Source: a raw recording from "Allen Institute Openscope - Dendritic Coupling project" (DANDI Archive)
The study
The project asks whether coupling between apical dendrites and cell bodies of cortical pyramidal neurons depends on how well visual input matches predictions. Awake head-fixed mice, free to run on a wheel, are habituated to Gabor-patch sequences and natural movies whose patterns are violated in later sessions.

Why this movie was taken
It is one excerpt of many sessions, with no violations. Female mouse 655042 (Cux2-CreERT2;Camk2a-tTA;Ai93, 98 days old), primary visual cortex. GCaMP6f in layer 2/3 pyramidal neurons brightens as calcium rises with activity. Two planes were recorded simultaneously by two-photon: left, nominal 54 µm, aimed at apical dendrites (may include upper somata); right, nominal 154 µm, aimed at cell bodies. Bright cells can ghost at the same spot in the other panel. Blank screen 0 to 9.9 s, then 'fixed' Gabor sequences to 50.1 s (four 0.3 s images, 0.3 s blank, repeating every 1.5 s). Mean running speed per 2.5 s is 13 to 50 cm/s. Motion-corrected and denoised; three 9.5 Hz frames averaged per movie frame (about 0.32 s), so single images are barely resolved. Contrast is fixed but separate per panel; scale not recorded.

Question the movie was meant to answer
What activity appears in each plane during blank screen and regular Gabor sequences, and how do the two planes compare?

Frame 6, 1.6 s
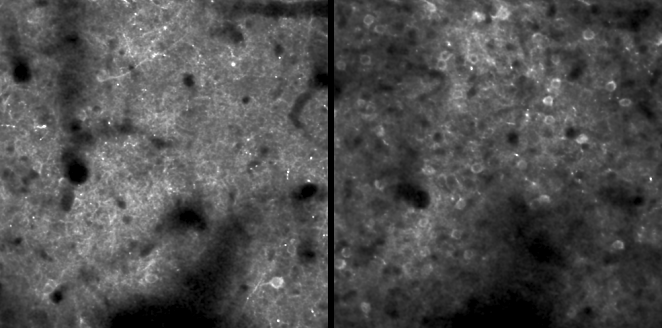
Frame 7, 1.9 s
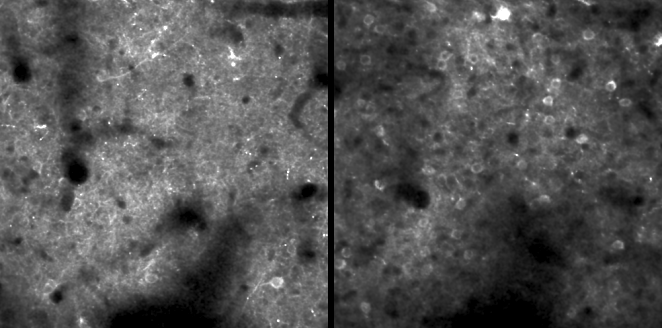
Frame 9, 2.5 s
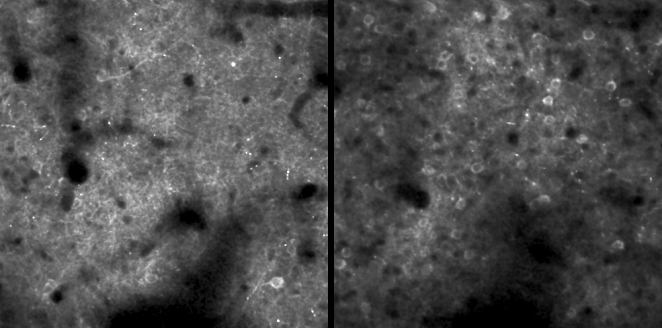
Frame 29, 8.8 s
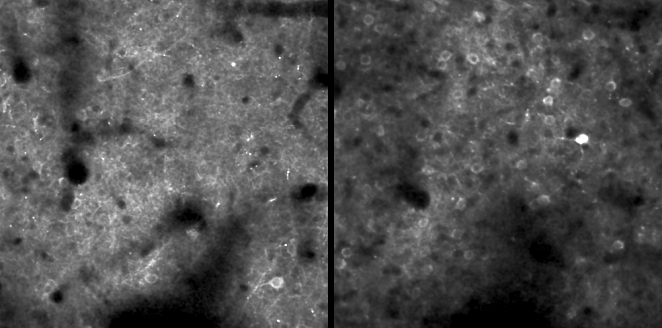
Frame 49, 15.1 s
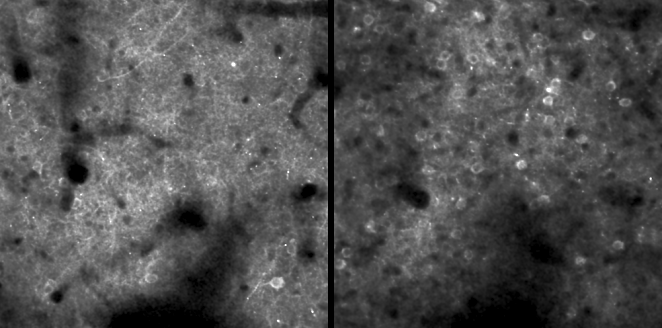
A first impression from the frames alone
A scattered set of tiny puncta lights as one group at 1.3, 15.1 and 38.5 s, with an upper-edge body. Seen: several spots much smaller than a soma, separated by many soma widths, are bright in the same frames (1.3 to 1.9 s under blank, 15.1 s, 38.5 s) and weak or absent in many others. The elongated upper-edge body is lit at the same times. Neighbouring rings do not change with them. Known: L2/3 pyramidal cells send long horizontal axon collaterals, and their dendrites cross a plane as dots. Inference: the puncta may be boutons or cut branches of one neuron, possibly the upper-edge cell, so one cell's output arbor could be visible by its shared activity. The times fall at different sequence phases or in the blank, so the set does not look image-locked. The notes treat these somata singly and do not describe the puncta. Membership was judged by eye, some members also light at other times, and two puncta lie on the same scan line, so this is tentative.

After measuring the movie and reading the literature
Ten scattered dots flash together across two depths
Ten tiny dots scattered through two depths of visual cortex brighten together over 50 s, along with a blurred streak at the picture's upper edge, so they are probably branches of one nerve cell, perhaps its output fibre, although no branch joining them can be seen.

What decides between axon and dendrite, tracing in a structural stack and unclipped full-session traces, could not be run. What follows is correlation in one 50 s excerpt of one mouse.

In layer 2/3 of visual cortex a few dots, far smaller than a cell body, brighten together. The reader named four, plus an elongated body at the upper edge. All are there. The four and a fifth are the only compact spots that rise at all three named frames. Of 306 small active spots found without choosing by eye, 10 form one set, six in the deep plane and four elsewhere in the shallow plane; every pair correlates at 0.83 or more over about six transients, against a median of 0.01 for the other 296 and a largest null cluster of 4. Slow trend or activity shared with the other spots does not explain it. The edge of the set is soft: several further places reach 0.7-0.86.

I first rejected the upper-edge body, wrongly. Two structures overlap there: a ring soma that fires on its own (r 0.26), and a streak with a blurred patch that follows the dots at 0.74 and 0.88, unchanged once the soma is regressed out.

The simplest reading is one neuron, perhaps with its out-of-focus body or thick dendrite at the edge. Some dots would then lie too far away for a layer 2/3 dendrite, which favours axon, but this rests on an inferred scale and an unproven parent. Dendrites remain a live rival, and so does common drive of several cells: sets in two other mice include several somata. Against a single uniform signal, transient sizes and decay times differ between dots, though clipping affects three of them.

The movie's making matters. Averaging three frames limits simultaneity to about 0.3 s, and averaging with denoising raises correlations generally; neither should give ten separated spots a private time course that 296 others lack. The excerpt is 480 of 37,455 raw frames, so longer data could split the set. In-plane shifts are at most 0.1 px; axial motion was not measured directly.

Comparable wide sets occur in 4 of 5 other movies, three of them with soma-sized partners, so this is not unusual. The record does not mention it; no paper on this dandiset was found. Grouping distant axon or dendrite spots by correlation above 0.8 is established (PMC12121936), and the sister dataset's paper suggests merging such pairs (PMC10192216). What is new is only this instance across two depths.

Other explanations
1. Dendrites of one cell, cut where they cross each plane: about 30%. For: tuft branches of one neuron correlate at r 0.92 (PMC6974354); the edge streak is thick and dendrite-like. Against: isolated dots, long spread (scale inferred). Not excluded.
2. Several cells or axons driven together (arousal, running, synchronous network event): about 18%. For: running r 0.39; graded further members; several somata join the sets in 15984158 and 15984038. Against: 296 other spots do not join; correlation survives removal of their shared components.
3. Motion or focus: under 3%; shifts 0.1 px or less. In-plane shift does not measure axial motion directly; that is argued only from 296 spots not following.
4. Crosstalk or line noise: under 3%; different coordinates in the two planes and many scan lines.
5. Ring soma at 9,99 as parent: under 5%; r 0.26, most active when the dots are dark.
6. Halo of the ring soma explaining the edge patch: about 10%; the patch has r 0.17 with that soma and partial r 0.88 with the set, while areas around nine other somata reach at most 0.73.
7. Chance: null cluster 4 against 10.

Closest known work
Nearest: PMC12121936 (opened): disconnected axon or dendrite ROIs far apart in a field belong to one neuron and are grouped by correlation (r 0.8, hierarchical clustering), checked on hippocampal CA3 axons. Same: principle and threshold. Differs: hippocampus, with ground-truth groups. Left as new here: only this instance, a group spanning two depths in dense V1 labelling.
PMC10192216 (opened): sister V1 data; pairs above 0.8 may be one cell. Differs: dendrite or soma ROIs.
PMC6974354 (opened): V1 layer 5 tuft branches r 0.92; compartments two planes apart (170 µm) also correlated. Differs: sparse, traced dendrites.
PMC12488484 (opened): boutons of one corticostriatal axon share most transients but differ in some. Differs: striatum, visible axon.
PMC13476559 (opened): nearby thalamic boutons likely share an axon. Abstracts only: PMC5792425, PMC6664352.

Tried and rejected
My own first rejection of the upper-edge body (mixed region) is withdrawn. My first statement that no soma-sized region follows the set (best 0.57) is withdrawn: that search missed the patch at 16,101 (r 0.88). The body at 12,169 was checked as a candidate and is not it (r 0.4), although a small spot on its rim at 6,166 reaches 0.86. Spot 43,114, lit at 1.6 s, is not a member (r 0.23-0.35). Other wide clusters here are weaker after slow-trend removal: 8 spots minimum 0.32, 7 spots 0.12. A demixing by NMF did not isolate the edge structure (best r 0.41). The ring soma's apparent sequence locking (p 0.008) was one exploratory test on the mixed region and is not claimed. Checks gave no output and were replaced.
CANNOT BE RUN HERE: structural z-stack tracing, unclipped traces at 9.5 Hz, whole-session correlations, matching across days.

